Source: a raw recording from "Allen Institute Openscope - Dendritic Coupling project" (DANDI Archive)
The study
Mice were habituated to Gabor-patch sequences and natural movies whose patterns were violated in later sessions. The project asks whether coupling between apical dendrites and cell bodies of cortical pyramidal neurons depends on how well visual input matches predictions.

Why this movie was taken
It is one of many recordings, not chosen for what it shows, from a session with only habitual forward movies. Awake, head-fixed female mouse 641331 (Rbp4-Cre;Camk2a-tTA;Ai93, 160 days), free to run on a wheel; anteromedial visual area. Layer 5 pyramidal neurons express GCaMP6f (brighter when calcium rises). Two planes, two-photon, simultaneous: left, nominal 15 µm, aimed at apical dendrites; right, 365 µm, aimed at cell bodies. Contrast is fixed separately per panel; bright cells may ghost into the other panel. Clip 0 to 39.56 s, 135 frames, each averaging 2 raw frames (6.8 Hz), then smoothed, with a 3-frame running mean, so fast events are blurred. Motion-corrected; scale not recorded. Movies: 'worms' 0.7-9.7 and 20.7-29.7 s, 'Touch of Evil' 10.7-19.7 and 30.7-39.6 s; 1 s blanks between. Running (cm/s, 2 s means): 26 9 41 1 0 1 0 2 42 24 0 1 40 20 9 12 1 0 1 18.

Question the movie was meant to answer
What calcium activity, if any, appears in each plane, and does it relate to the movies, running or the other plane?

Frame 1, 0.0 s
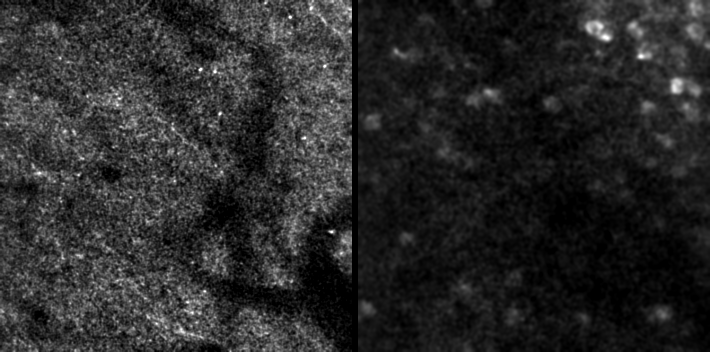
Layer 5 pyramidal neurons are the output cells of this higher visual area, and each spans much of the cortical depth. Basal dendrites near the cell body mainly collect local and feedforward input, while the apical trunk climbs to a tuft in layer 1, where feedback and modulatory axons end. Work elsewhere shows that back-propagating spikes and dendritic calcium spikes can link the two compartments, and GCaMP6f reports the calcium that enters with either. The experiment samples both depths to ask how tightly they are coupled; here the films are familiar and unviolated, so this is a baseline, with running as a second drive.

At this moment the mouse is running (26 cm/s on average over the first 2 s) and the first film has not begun. In the deep plane, somata stand out as round profiles, some with dim centres, as expected when GCaMP stays out of the nucleus. A cluster in one corner is much brighter than the rest, from activity, higher expression or uneven optics; one frame cannot say which. In the superficial plane, fine neurites and puncta, probably tuft branches, lie in diffuse neuropil crossed by dark bands, probably blood vessels. No tuft can be assigned to a soma.

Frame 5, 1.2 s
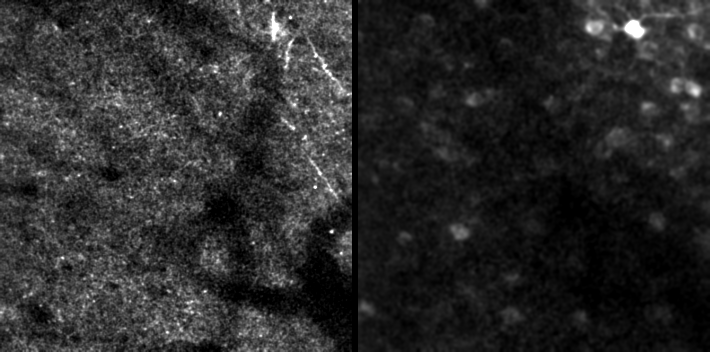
One layer 5 neuron in the bright cluster probably fires a burst: its soma is at its resting level at 0.6 s and the brightest in the plane at 1.2 s, and a thin process, probably a basal dendrite, lights up beside it. Over the same frames, several beaded tuft branches load with calcium across the same side of the superficial plane, while most of that plane stays quiet. Such a joint rise fits back-propagating spikes, a dendritic calcium spike or both, but smoothing hides which compartment led. The superficial bright spot directly above the soma may be a ghost or its trunk; the long branches have no deep-plane counterpart, so they are probably real.

The burst soma is not the only candidate partner. Two dimmer somata outside the cluster rise two- to threefold over the same frames, so the branches could equally belong to one of them. Other somata dim, so the response is sparse.

The first film starts at 0.7 s, during running, so one event cannot separate these drives.

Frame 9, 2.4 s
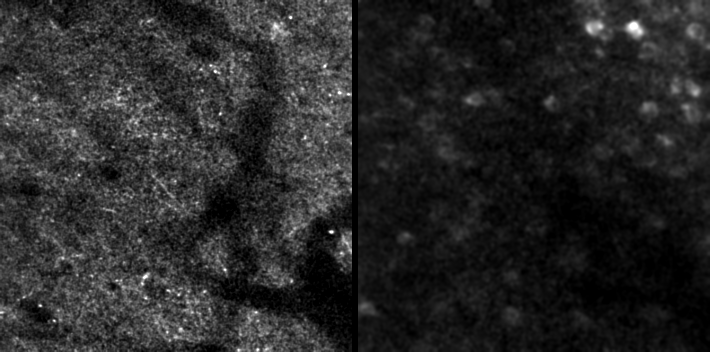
The first tuft event ends, and its timing points away from the brightest cell. The beaded branches fade from 1.5 s and are almost gone by 2.1 s, as is the thin process beside the bright soma, whereas that soma is still bright at 2.4 s. The two dimmer somata that rose with the branches peak at 1.5 s and are mostly down by 2.1 to 2.4 s, so either is a better candidate partner than the burst soma. Thin dendrites have more membrane per volume, so their pumps probably clear calcium sooner, and that would keep the burst soma possible, as would continued somatic spiking. The spot above that soma shrinks to a faint round glow, which could be a ghost remnant.

A second group of tuft branches, across the dark band, lights between 1.5 and 2.1 s as the first fades, and several thin segments elsewhere start to appear at 2.4 s. Separate tuft groups therefore activate in sequence, not as one wave. The film continues while mean running drops to 9 cm/s after 2 s, so the drive remains unresolved.

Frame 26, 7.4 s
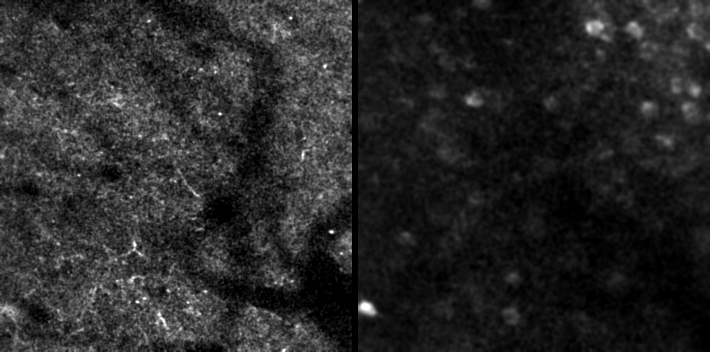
Layer 5 cell bodies fire in turn, while the tuft is active mainly at the start and end of the interval. About six short branches on both sides of the dark band stay lit from 2.4 to 3.0 s and then vanish. In the bright cluster, the first soma's neighbour loads with calcium by 3.0 to 3.5 s, and the first soma itself rises again with it; both are only about halfway down by 4.1 s. The branches go dark while both cells are still near their peaks, so those cells are poor partners for them. A third soma there is bright from 4.1 to 5.9 s. A soma at the opposite edge then jumps between 5.6 and 6.5 s, probably a strong burst, with a thin process beside it, and a dimmer mid-plane soma rises and falls with it; the edge soma is dimming by 7.4 s.

Superficial branches are mostly quiet through these later somatic events. At 7.4 s a forked branch and several separate segments are lit, on both sides of the dark band. Back-propagation takes milliseconds, so branches absent at the edge soma's 6.5 s peak probably reflect later tuft input or other neurons. A diffuse superficial glow does track that soma in position, which strengthens the ghost reading of the earlier spot.

The film runs throughout. Mean running peaks at 41 cm/s from 4 to 6 s, then falls to 1, so this last tuft activity comes during near-stillness.

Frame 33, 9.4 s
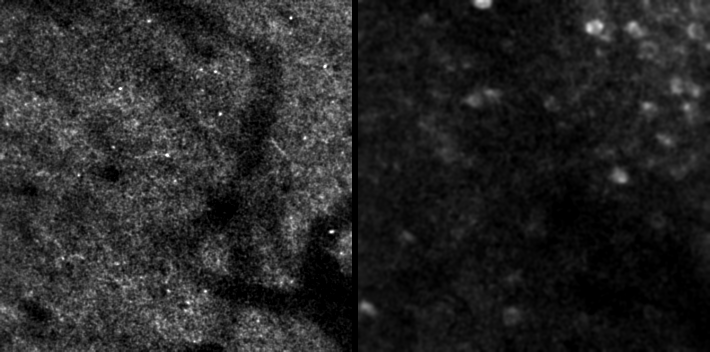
The tuft event ends quickly while cell bodies keep signalling, with no sign of a strict one-to-one link. The forked branch, the long branch and the bent segment across the dark band are all still lit at 7.7 s and nearly gone by 8.0 to 8.3 s. Their shared ending suggests a common event, either one neuron's spread-out tuft or several tufts sharing input. A focus shift is less likely, because bright puncta and vessel outlines persist. The edge soma fades more slowly and is still visible at 9.4 s, consistent with slower somatic calcium clearance or continued spiking.

New somata then take over: one at the plane's far edge brightens by 8.9 s, and an isolated one rises from 9.2 to 9.4 s. A thin tuft segment appears beside the dark band alongside the second, offset from it and linear, so it is unlikely to be its ghost; shared identity remains a guess.

Running averages about zero from 8 s, so these new events do not require locomotion. The film is still playing, but spontaneous activity could also explain them.

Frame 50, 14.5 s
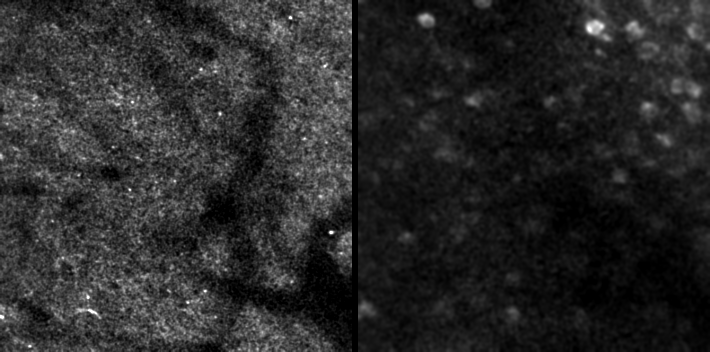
Tuft branches now activate one at a time while the mouse stays nearly still (running averages 0 to 2 cm/s). A short curved branch is bright from 12.1 to 12.4 s, fading by 12.7 s, dark at 13.6 s and bright again at 14.5 s. In that gap a long branch beside it lights from 13.3 to 13.9 s, ending at a bright punctum, and is nearly gone by 14.5 s. This alternation suggests separate dendrites, perhaps of different neurons, driven by local input; a small focus shift is possible, though puncta elsewhere persist.

The end of the first film is marked by cell bodies. A soma at the side of the bright cluster and a dim soma at the opposite edge of the plane both rise within about 0.3 s of film offset at 9.7 s, stay up through the blank and fall by 10.6 to 10.9 s. Both were also bright and falling at the start of the clip, in the blank before the film, so an off-response is likely; the mouse was still, so running did not cause it.

Other somata keep their own schedule. Another in the cluster peaks near 12.4 s and decays slowly, with a round superficial glow directly above it, probably a ghost. A more isolated soma flares around 12.4 to 13.0 s, the isolated soma active at 9.4 s rises again near 13.9 s, and one far from the cluster is bright by 14.5 s. The second film runs from 10.7 s, and this scattered timing shows no clear response to its onset.

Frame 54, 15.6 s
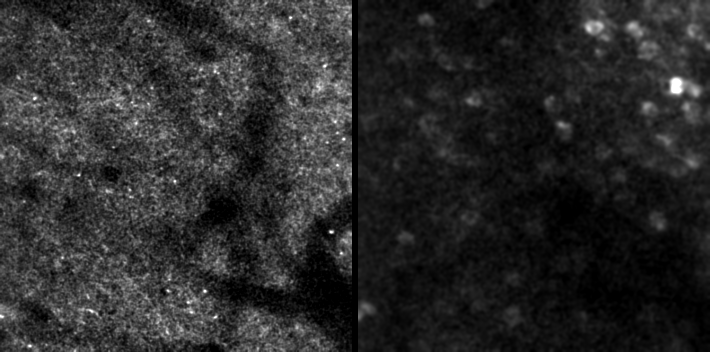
One layer 5 neuron in the bright cluster probably fires a strong burst: its soma is unremarkable at 15.1 s, jumps by 15.4 s and is brighter still at 15.6 s. The soma touching it barely changes, so the event belongs to one cell rather than to shared input or a focus shift. It is the same soma that rose at the previous film's end, so it responds on more than one occasion. Other somata rise less, one below the cluster from 15.4 s and an isolated one at 15.6 s, while the soma far from the cluster fades.

No tuft branch clearly lights with the burst. The curved branch was lit beforehand, is still bright at 15.4 s and has fallen to about a third at 15.6 s, as calcium clearance would do. Steady bright puncta keep their brightness through these frames, so movement out of focus is a poor explanation.

Mean running is only 2 cm/s here but 42 from 16 to 18 s. The burst may therefore accompany rising arousal or preparation to run, though one cell cannot show this, and the film, five seconds in, could equally be driving these cells.

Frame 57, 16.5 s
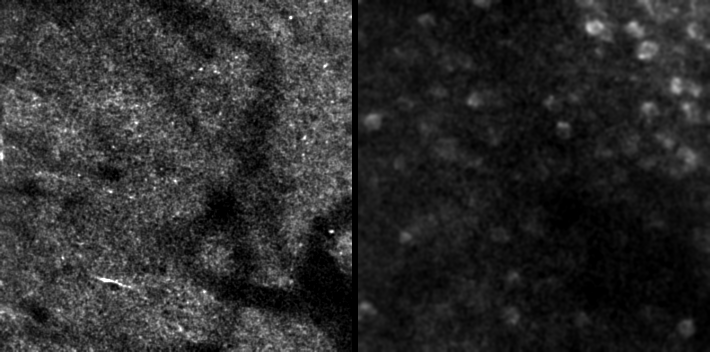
As the mouse enters a period of fast running (mean 42 cm/s from 16 s), a tuft branch lights just as the somatic burst ends. The bursting soma stays bright at 15.9 s, drops by 16.2 s and approaches its touching neighbour's level at 16.5 s. A straight superficial branch is absent at 15.9 s, lit at 16.2 s and brighter and longer at 16.5 s. This order argues against back-propagation from that burst. Local tuft input, perhaps modulated by arousal, or spiking in another neuron would fit better.

A new group of cell bodies rises together with the branch. A ring-shaped soma in the cluster and an elongated one below it brighten from 15.6 to 16.2 s, and dim somata at opposite edges of the plane appear by 16.2 to 16.5 s, one of them the cell that rose when the first film ended. A depth shift at running onset could mimic this, but steady bright puncta and vessel outlines keep their brightness, so calcium entry is the better reading. Running began as the film played on, so running and vision remain inseparable here.

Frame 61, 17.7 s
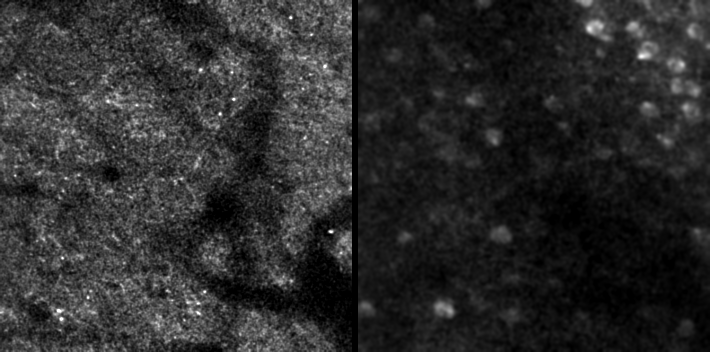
During this fast run, two tuft branches load and clear in overlapping sequence, again suggesting local dendritic events rather than one tuft-wide wave. The straight branch holds its calcium through 16.8 s, weakens by 17.1 s and is gone by 17.4 s. A thinner, bent neurite elsewhere emerges at 16.8 s, peaks near 17.1 s and is almost lost by 17.7 s. Each may belong to a different neuron, or to separate parts of one tuft.

Cell bodies turn over on their own schedule. One mid-plane soma appears at 17.1 s and stays lit, while a soma near the plane's edge fades. Two somata outside the cluster then brighten strongly by 17.7 s, after both branches have decayed, so no tuft event visibly accompanies them. Their rise probably reflects spiking, perhaps favoured by locomotor arousal or by the film, which continues. Steady puncta overhead do not dim, so a running-related depth shift is not needed to explain the turnover.

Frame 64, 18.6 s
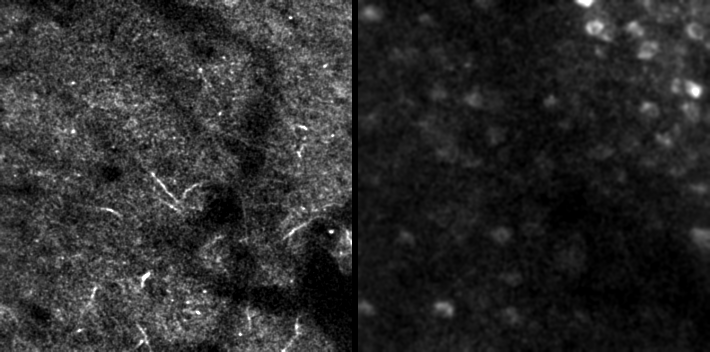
Many tuft branches now load with calcium together, unlike the one-at-a-time events earlier in this run, and two cell bodies rise with them. At 18.0 s the superficial plane has no strong branch. By 18.3 s a V-shaped pair, a curved segment, a short thick segment and others are lit on both sides of the dark band, and most brighten further by 18.6 s. Such synchrony fits a dendritic calcium spike or back-propagating burst filling one wide tuft, or several tufts sharing input. About six of these branches also lit together, more weakly, at 2.4 to 3.0 s, with fewer companions. Dendrites that switch on as a set twice probably belong to one tuft, or to tufts with a common drive.

Two somata, at the cluster's side and at the plane's edge, jump by 18.3 s, making them candidate partners. Neither was rising when the same branches lit the first time, which weakens both; the true soma may lie outside the field, and smoothing hides which compartment led. Other somata fade, so this is not a plane-wide rise.

Running averages 24 cm/s after 18 s, down from 42, and the film continues. Steady puncta keep their brightness as the branches appear, so the event is calcium entry rather than movement into focus.

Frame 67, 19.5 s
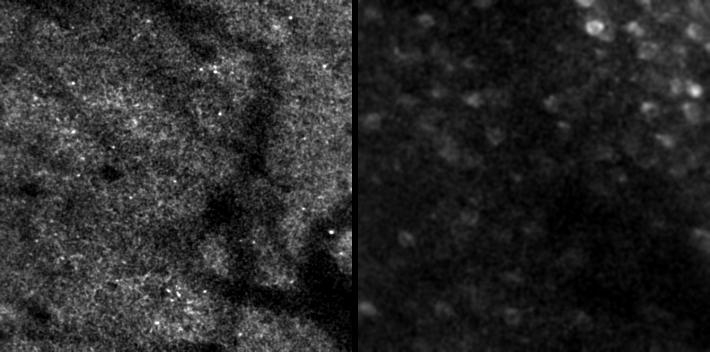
The widespread tuft event ends as abruptly as it began: the V-shaped pair, curved segment and scattered branches hold steady through 18.9 s, weaken together at 19.2 s and are essentially gone by 19.5 s. Fast calcium clearance from thin dendrites after one shared event would produce this, whether in one wide tuft or several. Focus does not explain it: steady puncta and vessel outlines keep their brightness throughout the event, and the plane does not slide sideways, although the mouse is running (mean 24 cm/s).

The two candidate partner somata do not settle which cell took part. The one at the cluster's side and the one at the plane's edge both lag the branches and retain about 40% of their rise at 19.5 s, as slower somatic clearance or a few further spikes would give. Another cluster soma stays bright, and several somata that had lit late in this run fade. The film is still playing, so this ending is not an offset response.

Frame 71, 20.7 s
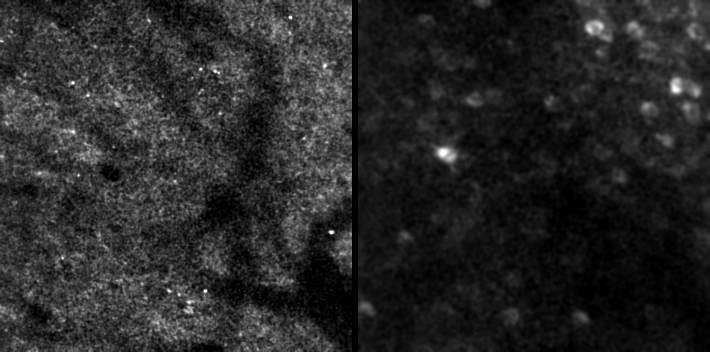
Several layer 5 cell bodies fire during the blank between films, without a clear tuft event. The soma at the cluster's side that rose when the first film ended does so again: at its resting level at 19.5 s, it is loaded by 19.8 s, very bright through 20.4 s and falling by 20.7 s. A small soma touching another cluster cell, one near the far side of the plane and the dim edge soma rise in the same window, while the adjacent soma that was bright at 19.5 s fades. Outside the cluster, another neuron probably bursts later: faint at 20.1 s, it is obvious at 20.4 s and brighter at 20.7 s, with a short process beside it.

These first rises follow film offset at 19.7 s within about 0.3 s. Mean running also drops from 24 to 0 cm/s after 20 s, but the mouse was already still at the previous offset, and the two films differ, so a response to the film's disappearance fits better than stopping or film content. The later neuron rises before the next film starts at 20.7 s, so film onset cannot have triggered it.

The faint superficial glow above that neuron is probably its ghost.

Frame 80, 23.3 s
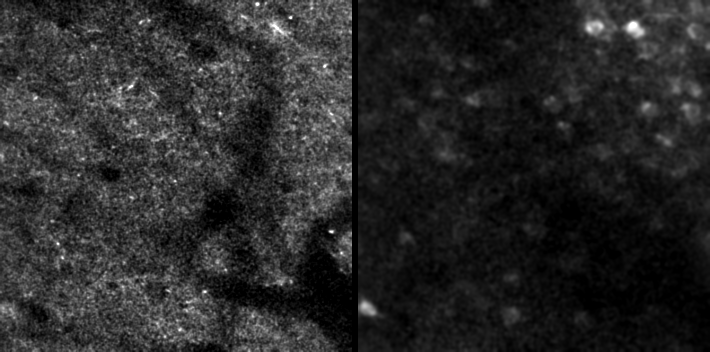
The tuft becomes active again while the mouse is nearly still (means 0 then 1 cm/s), after a quieter spell. The isolated neuron's burst ends first: its soma dims steadily from 21.3 s and is near background by 23.0 s. In the cluster, the soma that burst just after the first film's first onset rises again, modestly, from 21.6 to 22.1 s.

By 23.0 s a straight tuft branch and several short segments across the dark band are lit, and most persist at 23.3 s. The edge soma also rises from 22.7 s and brightens further, whereas that cluster soma jumps only at 23.3 s. The straight branch lies directly above the cluster soma, so the compact spot added there at 23.3 s is probably partly ghost. The linear branch precedes the jump and is probably real. Shared input or one wide tuft coupled to the edge soma could explain this.

The film's first showing offers a partial match. The same cluster soma was bright over this stretch then, with a second rise near 3.2 s, so its response may follow the film with variable size and delay. The tuft branches lit at that point were different ones, and the edge soma was silent. Running resumes after 24 s, so rising arousal is possible.

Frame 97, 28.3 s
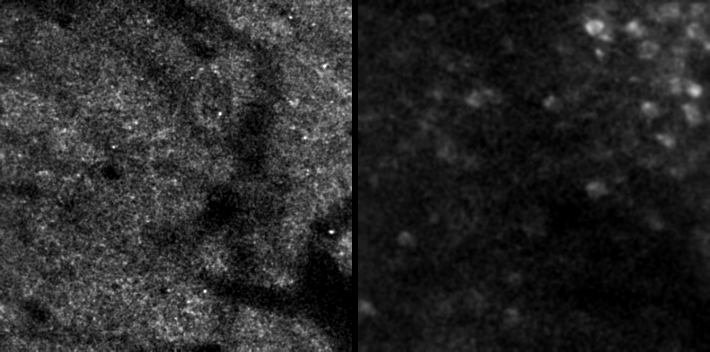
One layer 5 cell body dominates this running bout, while the tuft shows no comparable event. The soma at the cluster's side climbs modestly by 25.1 s, is intensely bright at 26.0 and 26.6 s and loses about two-thirds of its rise by 27.5 s, then stays above rest. This fits sustained or repeated spiking. Its touching neighbour stays much dimmer, so a depth shift or shared drive alone is unlikely.

The branches lit at 23.3 s are gone by 24.2 s, as the edge soma dims. A compact glow stays above the first cluster soma until that cell fades by 25.1 s, and another accompanies the new burst, which strengthens the ghost reading. Brief tuft events could still have fallen between these frames.

The same film passage at its first showing held some of the same activity. This very soma was bright then too, from 4.1 to 5.9 s, and a dim mid-plane soma rises near 26.3 s as it did near 6.5 s, although the edge soma that jumped then now stays dim. Mean running is 40 cm/s from 24 to 26 s, almost matching the 41 of the first showing, so film and running could each explain the match. A different soma outside the cluster appears by 28.0 to 28.3 s, probably from spiking.

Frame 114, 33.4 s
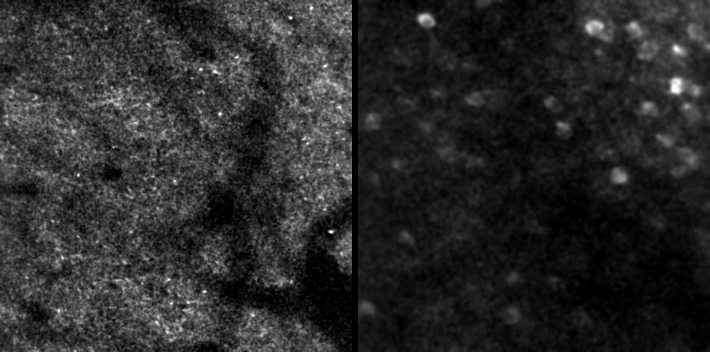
Layer 5 produces a strong, localised tuft event near the end of the first film, then a mostly somatic episode in the next. From 28.6 to 29.5 s several thick, branching dendrites are loaded with calcium on one side of the superficial plane. A mid-plane soma brightens at about the same time, peaking slightly later, but it lies well away from them. As they fade, a different long branch and a curved segment nearby light from 29.8 to 30.4 s, in the blank, and are gone by 30.7 s. A dendritic calcium spike or back-propagating burst in one tuft could produce each event, though the soma may lie outside the field. Vessels and puncta persist, so movement alone is unlikely.

The cluster-side soma and the dim edge soma rise once more at film offset (29.7 s), more weakly, making three offsets out of three. No widespread response follows the next film's onset at 30.7 s.

Between 32.8 and 33.4 s several scattered somata brighten, one with a thin process, with only short tuft segments lit. Three of them, the process-bearing cell, the isolated cell and the one below the cluster, also rose at this point in this film's first showing (13.3 to 14.8 s), when the mouse was still throughout. Mean running now falls to 1 cm/s after 32 s, so stopping may add to the response, but film content is the better common cause.

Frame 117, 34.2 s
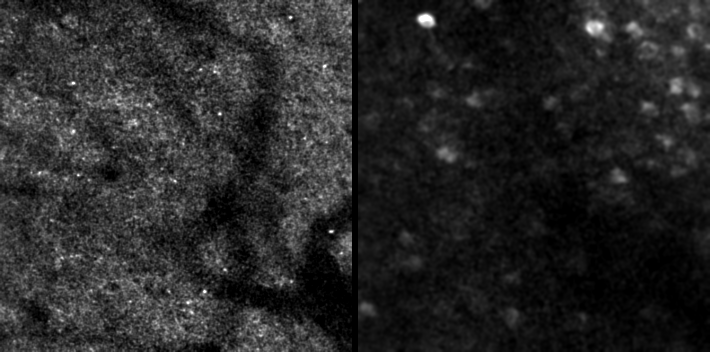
The near-coincident somatic episode breaks up, with each layer 5 neuron following its own course. The neuron with the thin process keeps gaining calcium through 34.0 s and is still very bright at 34.2 s, probably from continued spiking. In the cluster, two bright somata hold until 34.0 s and then drop sharply, while a nearby ring-shaped soma changes little. A mid-plane soma has already faded by 34.0 s, as one outside the cluster rises. This staggering fits a shared trigger, perhaps film content, followed by spike trains of different length.

No tuft branch clearly lights with the sustained burst, so strong somatic calcium again has no visible partner at this depth. The isolated soma makes the same point: it is as bright at 33.7 s as it was near 9.7 s, yet the thin segments beside the dark band that lit with it then stay dark now. If they are its dendrites, soma and tuft coupled on one occasion and not the other. Work in primary visual cortex found that about 40% of layer 5 somatic events fade before the tuft (PMC6974354). A faint round glow directly above the bursting soma is probably its ghost. Puncta hold steady, so a focus shift does not explain the losses. The mouse is nearly still, so running is not needed to sustain this burst.

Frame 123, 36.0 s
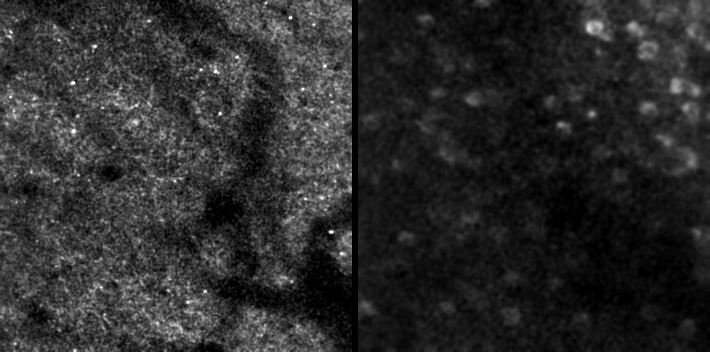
The sustained burst ends, and after a short lull layer 5 answers the film again. Calcium leaves the bursting soma in a smooth decline: much dimmer by 34.8 s, faint by 35.4 s and only an outline at 36.0 s. The lack of a rebound suggests that spiking stopped and pumps are restoring resting calcium, while the brightest cluster soma stays bright. From 35.4 s two small profiles appear close together outside the cluster, and by 36.0 s the elongated soma below the cluster, the ring-shaped soma and the cluster-side soma have all gained calcium.

Most of these cells rose at the same point in this film's first showing. One of the small profiles, the soma below the cluster and the ring-shaped soma did so from 15.4 to 16.2 s, at similar size. The cluster-side soma, which burst abruptly then, repeats with only about a quarter of its former rise, and the second small profile is new. Such a repeat in several cells favours a film-locked response with variable gain, as described for movie responses in primary visual cortex (PMC8397750). The mouse was nearly still at both times (2 and 0 cm/s), so running cannot explain it.

No tuft branch clearly lights. Steady puncta keep their brightness, so slow depth drift is not needed to explain the new profiles.

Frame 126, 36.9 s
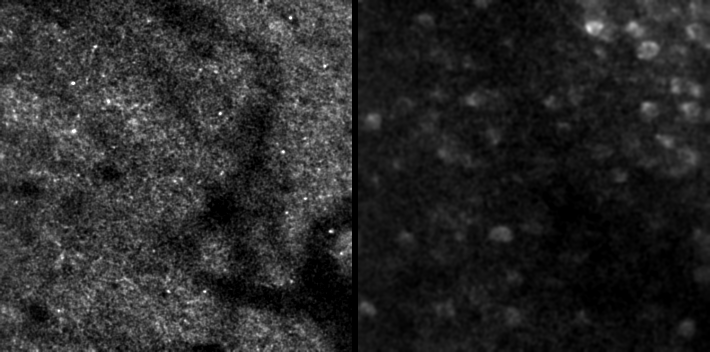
Layer 5 continues a film-locked sequence while the mouse stands still. The dim soma at the opposite edge from the cluster rises by 36.3 s and holds, a soma in the far corner follows, and the ring-shaped cluster soma stays bright, whereas the two small profiles fade from 36.3 s and are nearly lost by 36.9 s. An isolated soma far from the cluster also appears by 36.3 s and brightens to 36.9 s. Modest spiking would explain each, and none approaches the sustained burst that ended earlier.

The same edge, corner and ring-shaped somata rose in the same order at this point in the film's first showing, between 15.6 and 16.8 s, to nearly the same brightness; the isolated soma lit then as well, about a second later in the film. The mouse was running fast then (mean 42 cm/s) and hardly moves now (1 cm/s), so film content rather than running or running-related brain movement is the likely drive.

In the tuft, only short, faint segments emerge, too weak to call a dendritic event, and the straight branch that lit at this film point before does not return. The repeat is therefore clear in the cell bodies but not in the tuft at this depth.

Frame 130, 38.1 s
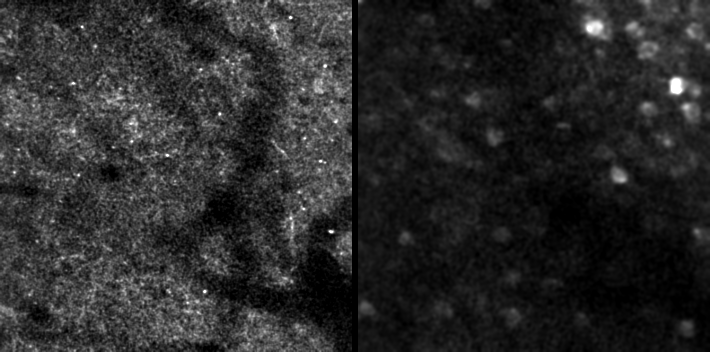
One layer 5 neuron in the bright cluster probably fires a strong burst: its soma is little changed at 37.2 s, jumps by 37.5 s and stays intensely bright through 38.1 s. Its touching neighbour does not brighten with it, so neither movement nor shared drive alone explains the rise. A second cluster soma brightens gradually, a mid-plane soma rises from 37.2 s as it did at this point in the film's first showing, and the isolated soma below the cluster rises clearly only at 38.1 s.

Several short tuft segments on both sides of the dark band also become distinct at 38.1 s. That lags the first burst by about 0.6 s but coincides with the isolated soma, and three of the segments are the ones that lit with that same soma near 9.4 s. Two joint activations make a shared neuron more likely, although the segments stayed dark when the soma was active near 33.7 s, so the link is neither proven nor constant. The round glow above the bursting soma is probably its ghost.

The burst starts during near-stillness and mean running rises to 18 cm/s after 38 s, so preparatory arousal is possible. The bursting soma itself was quiet at this film point in the first showing, so its burst is not simply film-locked, unlike its mid-plane companion.

